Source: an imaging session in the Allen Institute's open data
# A five-hertz beat and a band of fast-motion cells in mouse visual cortex

When stripes drifted past this mouse at one cycle per second, its visual cortex often answered at nearly five. On about a third of all trials, neurons at every recorded depth rose and fell together in a rhythm that the stimulus did not contain. The stripes also failed to raise the total amount of activity. They quietened the neurons that were busiest on a blank screen and handed part of the activity to others. And the cells that favoured very fast motion were concentrated in a thin band, directly above a busy sheet of cells that the same motion strongly suppressed.

Through all of this, a few dozen neurons were enough to tell which way strong stripes were moving. These observations come from one hour in one animal.

## The circuit and the experiment

Primary visual cortex receives the eye's signals through the thalamus. They arrive mainly in layer 4 and pass up to layers 2 and 3, which send them on to other cortical areas. Excitatory neurons there prefer particular orientations, directions and speeds. Inhibitory neurons limit how many of them can fire at once, and the cortex talks back to the thalamus, forming a loop that can oscillate.

The mouse was a head-fixed male, four and a half months old. Its neurons, excitatory and inhibitory alike, carried the fast calcium indicator jGCaMP8s, tethered to ribosomes to concentrate it in the cell body. A two-photon microscope followed 2,730 neurons, after removal of likely duplicates, in eight stacked planes. Each plane was 400 µm wide, and they lay from 50 to 320 µm deep. Each cell was sampled about 11 times a second. Because pairs of planes were visited in turn, the population as a whole was sampled 43 times a second, fast enough to resolve the rhythm.

The mouse had no task. It watched 1,093 gratings, each drifting for two seconds in one of eight directions, with one second of grey between them. They came in four 14-minute blocks. The first and third varied contrast from 5% to 80% at a drift rate of 1 Hz. The second and fourth varied the drift rate from 1 to 15 Hz (25 to 375 degrees per second) at 80% contrast. There were also 27 blank trials and, in the middle, six minutes of grey screen. Running and pupil size were not available. Below, "activity" means firing as inferred from calcium signals.

## 1. Gratings set off a rhythm that nearly every neuron follows

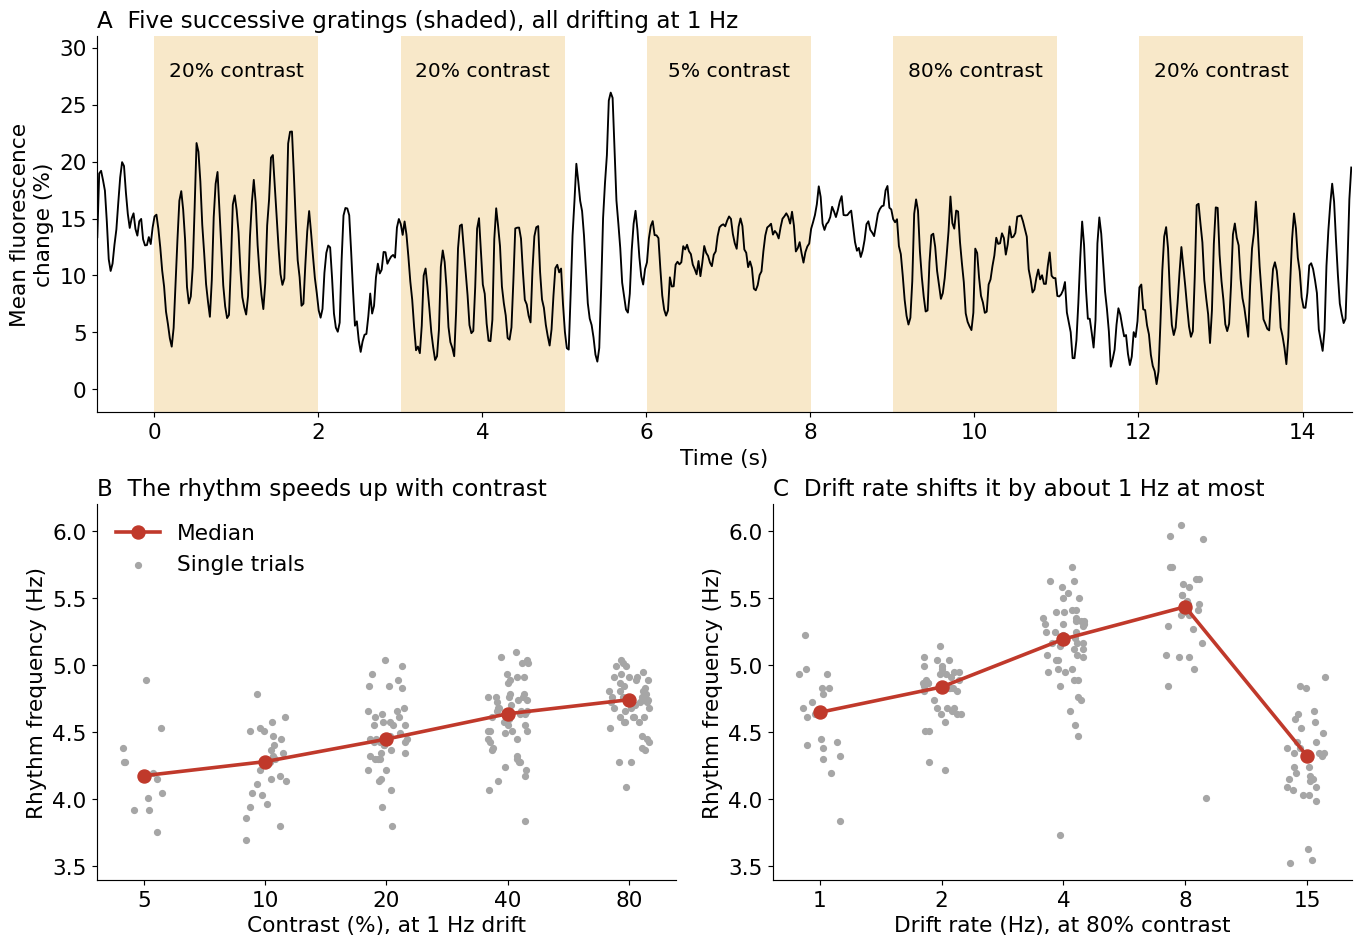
The upper trace shows the average of all neurons during five successive gratings, in a strongly rhythmic stretch. Over the session, 349 gratings (32%) evoked a large, sustained oscillation. Its median frequency was 4.7 Hz, and mean fluorescence swung by about 8% from trough to peak. Another 44% evoked little or none, and the rest fell between, so trials tended towards one of two modes. No blank trial produced a sustained rhythm of this kind, nor did any of 177 two-second stretches of the long grey screen.

The rhythm began with a pause. Population fluorescence dipped to a trough 270 ms after the onset of the faintest grating and 150 ms after the strongest. For identical stimuli, the early dip was about 2.5 times deeper on trials that went on to oscillate.

Participation was wide but sparse. Even with the glow of surrounding tissue fully subtracted, 92% of neurons were locked to the rhythm, rising in the same half of the cycle. Large calcium jumps were about 20 times more common at the best phase than at the worst. Yet only about 3% of cells made such a jump on any one cycle. The rhythm opened brief windows for firing, and the stimulus decided which cells used them: a responsive cell oscillated 2.8 times more strongly for its preferred direction than for one at right angles. Brain movement is a poor explanation, since it would brighten some cells and dim others, regardless of their tuning.

Rhythms of 3–5 Hz are known from electrical recordings in mouse visual cortex (Einstein et al., 2017). They have been tied to the loop with the thalamus (Nestvogel and McCormick, 2022), although their source is disputed (see White et al., 2026). The opening dip suggests a cycle of inhibition and rebound. A deep pause was not enough, however, since faint gratings caused large dips and seldom a lasting beat. This recording cannot locate the pacemaker, or exclude an influence of the transgenic indicator.

## 2. The stimulus adjusts the tempo

Within the contrast blocks, stronger gratings made the rhythm both more likely and faster. It appeared on 11% of trials at 5% contrast and on 46–49% at the two highest contrasts. Its median frequency climbed through 4.2, 4.3, 4.4, 4.6 and 4.7 Hz as contrast doubled from 5% to 80%. The rise appeared in both contrast blocks, which began more than half an hour apart.

Drift rate also moved the tempo, but the cortex did not copy it. Gratings drifting at 1, 2, 4 and 8 Hz produced rhythms of 4.6, 4.8, 5.2 and 5.4 Hz. A 4 Hz grating, close to the circuit's own frequency, started the rhythm most often, on 49% of trials against 15% at 1 Hz in the same blocks. Yet it pushed the rhythm further away from 4 Hz. At 15 Hz the rhythm fell back to 4.3 Hz, as slow as for a faint grating. That value is not a stroboscopic image of the stimulus, because the rapidly sampled population signal held roughly a hundred times more power at the rhythm's frequency than at 15 Hz.

The circuit thus behaves as an oscillator with a period of its own, roughly 185 to 240 ms. A plausible reading is that stronger excitation ends each pause sooner. The 15 Hz grating was not simply a weak input, though. It caused the deepest opening dip and started the rhythm nearly three times as often as the faintest grating.

## 3. The state of the cortex shifts the odds of the rhythm

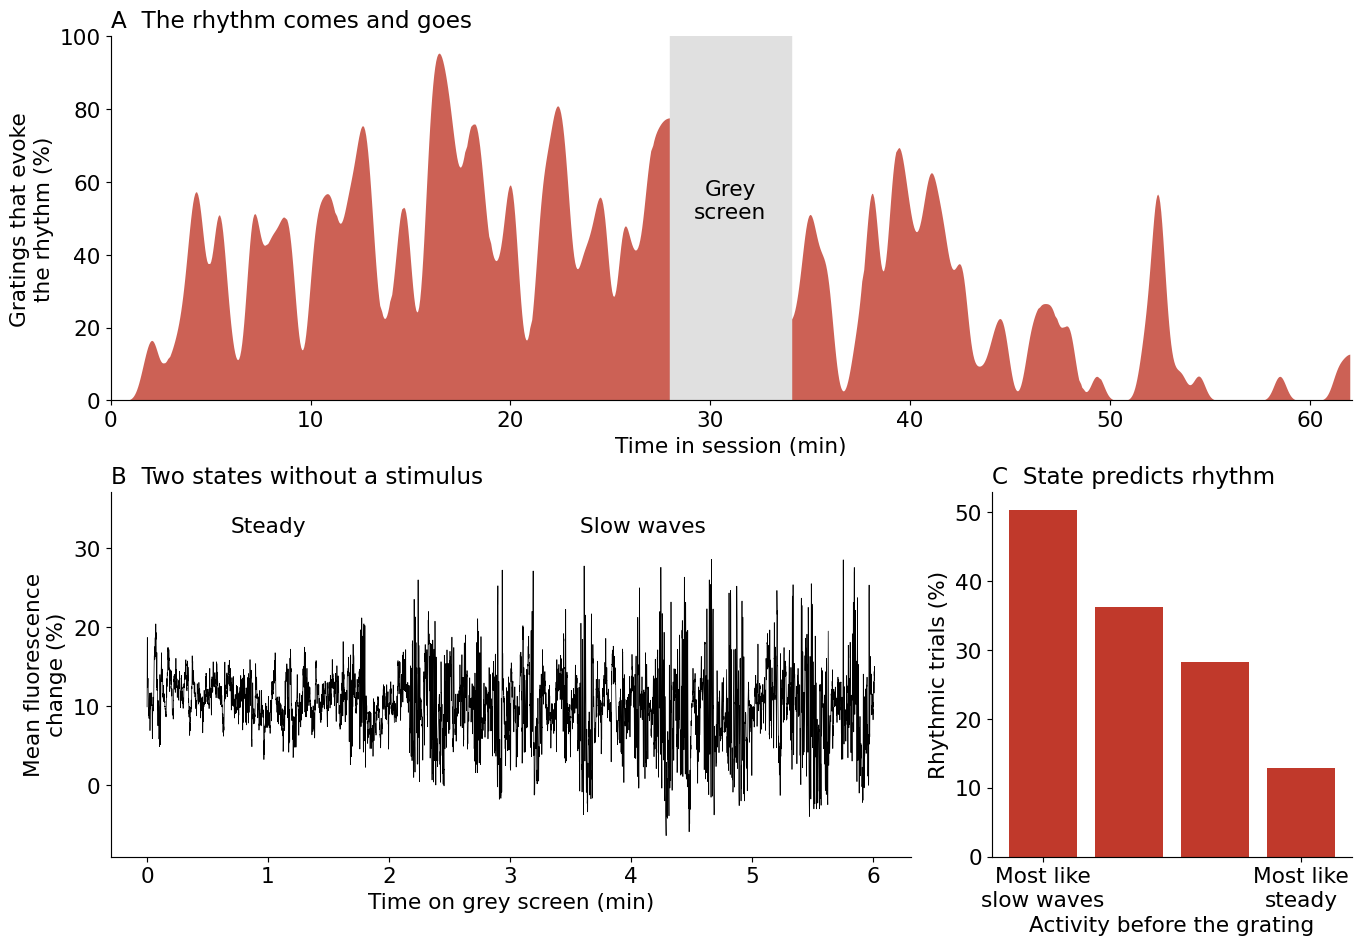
Gratings evoked the rhythm on 7% of trials in the first three minutes, on 47% from then until minute 43, and on only 9% in the last 19 minutes. Even within the rhythmic period it waxed and waned from minute to minute.

The grey screen exposed two underlying states. For about two minutes the population was steady. It then broke into bouts of irregular slow waves, with nearly nine times more power at 1–3 Hz and almost no change in mean activity. The two periods favoured different sets of neurons, and the balance between those sets just before a grating partly predicted what the grating would do. In the quarter of trials that most resembled the slow-wave state, 50% of gratings evoked the rhythm. In the quarter most like the steady state, 13% did. Within the rhythmic period alone the figures were 52% and 25%, so the link is not just a trend across the hour. There, only the steadiest quarter stood apart, and the other three all oscillated on about half of trials.

One guess is arousal. A resting or drowsy cortex may produce slow waves when left alone and a five-hertz beat when driven, while an alert cortex resists both. Without running or pupil measurements this cannot be tested, and Einstein and colleagues found the rhythm about equally likely at high and low arousal. Other work shows that stimuli made familiar over several days come to evoke 5 Hz oscillations (Gao et al., 2021). The rise here took only minutes, and familiarity would not explain the late decline.

## 4. Gratings change which cells are active and lower the total

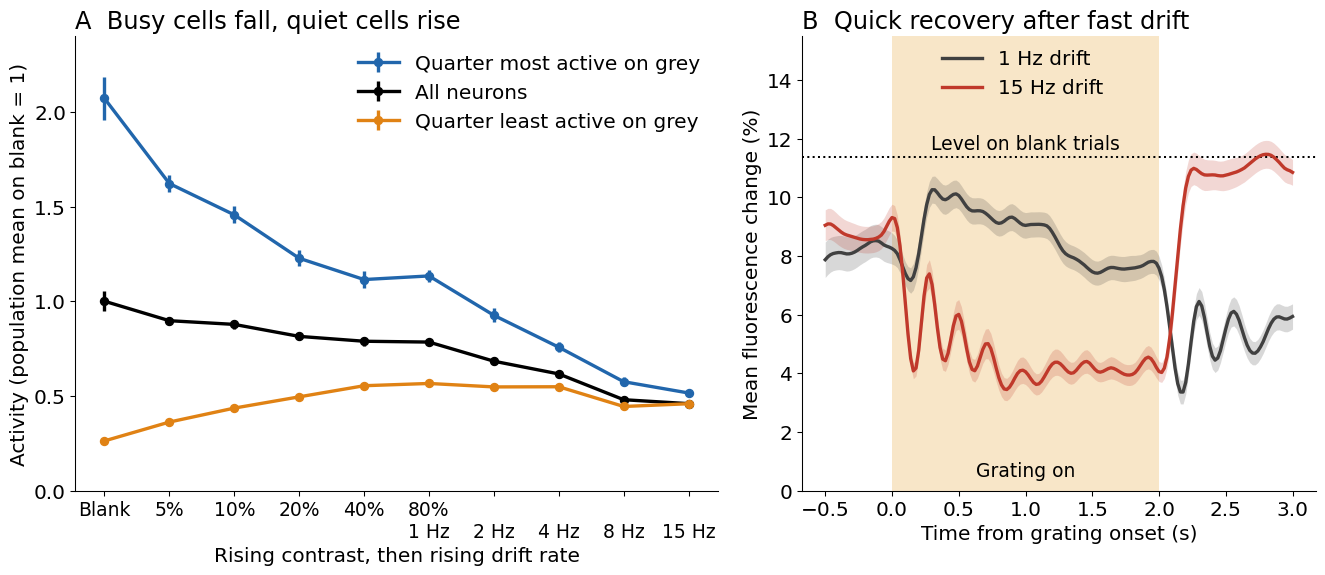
Under a strict criterion, 40% of neurons were excited by at least one grating. Another 30% were suppressed by high-contrast gratings, averaged over directions and drift rates, and were not detectably excited by any. Suppression won overall. A strong 1 Hz grating lowered mean activity to 78% of the level on blank trials, and a 15 Hz grating lowered it to 46%. Against the long grey screen the figures were 87% and 51%.

The fast-grating effect was the firmer of the two. It was nearly identical in early and late blocks, and every suppressed cell also dimmed in uncorrected fluorescence. The slow grating, on average, left activity where it had been in the preceding gap. Its effect also depended on state: activity was 64% of the blank level on rhythmic trials and 91% on non-rhythmic ones. The reduction vanished in the last block, when activity on blanks itself fell.

The mean hides an exchange, shown in the left panel. Take the quarter of neurons most active during the long grey screen and the quarter least active. On separate blank trials they differed 7.8-fold. A strong slow grating roughly halved the busy group's activity and doubled the quiet group's. At 15 Hz the two groups were almost equal. The rank correlation between a cell's grey-screen activity and its activity on other trials fell from 0.80 for blanks to 0.41 for strong slow gratings and 0.05 for the fastest. Activity also became more concentrated. The most active 5% of cells supplied 19% of it on blanks and 40% during a given 15 Hz grating.

Some structure survived the exchange. On the grey screen, cells with nearly identical direction tuning were slightly more correlated than cells with opposed tuning (0.04 against 0.02). Across pairs, grey-screen correlations resembled shared trial-to-trial fluctuations (r = 0.35) much more than they resembled tuning (r = 0.08). Spontaneous activity seems to reflect mainly common changes of state, with a faint imprint of visual preference.

Cells suppressed by contrast are classically put at 1–5% of visual neurons, and in mouse cortex they are prominent among VIP inhibitory cells (Millman et al., 2020). Thirty percent is too many for that small class, so most of these were probably excitatory. A likely cause is broad inhibition recruited by the grating, which only well-matched cells overcome, although a loss of excitatory input would look the same. Many suppressed cells might respond well to a smaller or finer pattern, and none was shown.

## 5. Fast-motion cells form a band above a strongly suppressed sheet

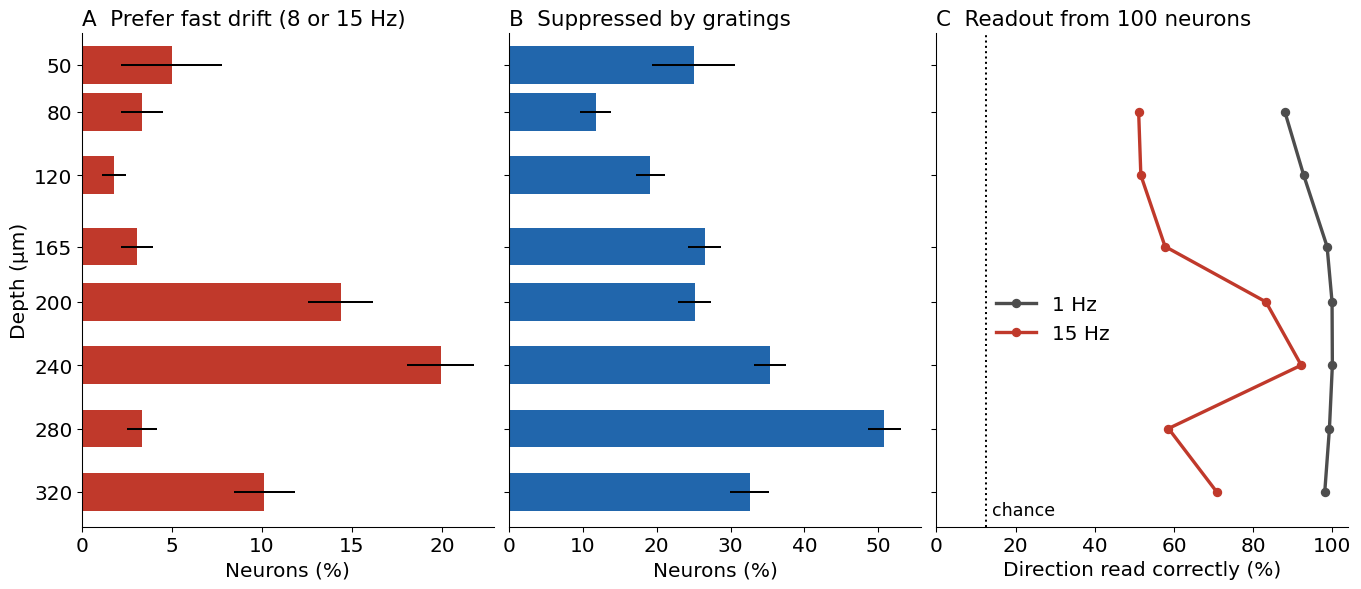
Neurons that were excited by gratings and preferred 8 or 15 Hz made up just 3% of the cells between 50 and 165 µm. They made up 14% at 200 µm and 20% at 240 µm. Only 40 µm deeper they dropped to 3%, before recovering to 10% at 320 µm. The band was not simply more responsive. Among cells excited in the drift-rate blocks, 34% preferred fast drift in the band, against 8% above it.

The band extended across the whole field and appeared in both drift-rate blocks and in uncorrected fluorescence. Single cells were less consistent: 54% of those preferring fast drift in the earlier block did so again in the later one, against 8% of the others. The band also carried more information. A hundred neurons at 240 µm identified the direction of a 15 Hz grating on 92% of held-out trials. The same number managed 58% at 165 µm and, depending on the readout, from 59% to about 75% at 280 µm. All three depths scored about 99% or better at 1 Hz.

Suppression grew with depth and peaked in the sheet at 280 µm. Suppressed cells made up 51% of it, compared with 35% at 240 µm and 12% at 80 µm. Only 21% of its cells were excited by any grating, compared with 51% just above. This sheet also had the most to lose, being about 2.6 times as active on grey as the planes above the band. A 15 Hz grating cut its activity to 22% of the blank level, which brought it down to roughly theirs. Earlier imaging found that responsiveness nearly doubles from upper layer 2 to layer 4 (O'Herron et al., 2020). This column followed that trend down to 200–240 µm, broke it sharply at 280 µm and recovered at 320 µm.

Cell bodies were smallest and most crowded at 240–280 µm, which suggests layer 4 or its upper border, though no marker confirmed this. One guess is that cells near that border receive a fast input channel, and that the same channel drives strong inhibition in the cells just beneath. With only one plane at each depth, the pattern needs repeating in other mice.

## 6. A few dozen neurons report direction, with or without the rhythm

For strong gratings drifting at 1–4 Hz, ten randomly chosen neurons identified the direction on 58% of held-out trials, where chance is 12.5%. Thirty neurons reached 87%, fifty reached 96% and a hundred reached 99%. Faint stimuli needed about ten times as many cells. At 5% contrast, 300 neurons reached 88% and the whole population 97%, even though mean activity hardly differed from that on grey.

Even the suppressed cells were informative. A hundred of them gave 97% for strong gratings, and they did as well when they had no excited neighbour whose light could leak in. How far a cell is pushed down depends on the direction of motion.

Responses were weaker during the rhythm, but this message survived. In 98 pairs of trials matched for stimulus and block, the 5% of cells best driven by that stimulus were 25% less active when the cortex oscillated. This agrees with the reduced responsiveness reported by Einstein and colleagues. But the population's trial-to-trial variance was also at least a third lower, and the whole population identified direction correctly on every rhythmic trial.

Thirty neurons even did better on the rhythmic trials, 80% against 71%. That advantage disappeared when the readout learned only from non-rhythmic trials (68% against 70%), so the evidence supports preservation of the code more than improvement. The probable reason is that the rhythm acts on nearly all cells together and leaves their relative preferences largely intact. Whether the mouse sees equally well during it was not tested.

## 7. The last grating shapes the following second

Slow and fast gratings left different after-effects, shown in the right panel of the third figure. When a strong 1 Hz grating ended, the population dipped, often rang for a few cycles, and stayed low. When a 15 Hz grating ended, fluorescence climbed back to about the blank level in 0.2 s, without overshooting it. Over the rest of the gap, activity averaged 105% of the blank level after fast gratings and 56% after slow ones. Four in five cells were brighter after the fast grating than after the slow one. The grey gap between stimuli was therefore not a neutral baseline.

This difference suggests two kinds of quiet. Fast gratings may hold cells down through inhibition that lifts as soon as the stimulus ends, while slow gratings may leave a longer-lasting fatigue in the pathway.

Any such fatigue did not single out the cells that had just responded. When a direction was repeated after a strong grating, the best-driven cells responded 14% more than after a different orientation (70 repeats). The gain was gone one trial later. It shrank to 8% once cortical state and leftover calcium were allowed for. Any true facilitation is thus small, but two seconds of stimulation left no sign of direction-specific adaptation a second later.

## What this column suggests

In this mouse, three properties of the visual response were partly separable. The grating's direction and speed chose which neurons fired, with fast motion favouring a particular depth. Broad suppression kept the total, on average, at or below its resting level. The stimulus and the state of the cortex together set the odds that the chosen cells fired in pulses about 200 ms apart.

The focal planes drifted by 5–8 µm and the image dimmed by up to 13% over the hour. Even so, a direction readout learned in the strongly rhythmic second block was 99.6% correct in the nearly rhythm-free last block. The cells were still visible and still carried the same code after the beat had faded. What had changed in the animal by then is the main question this recording leaves open.

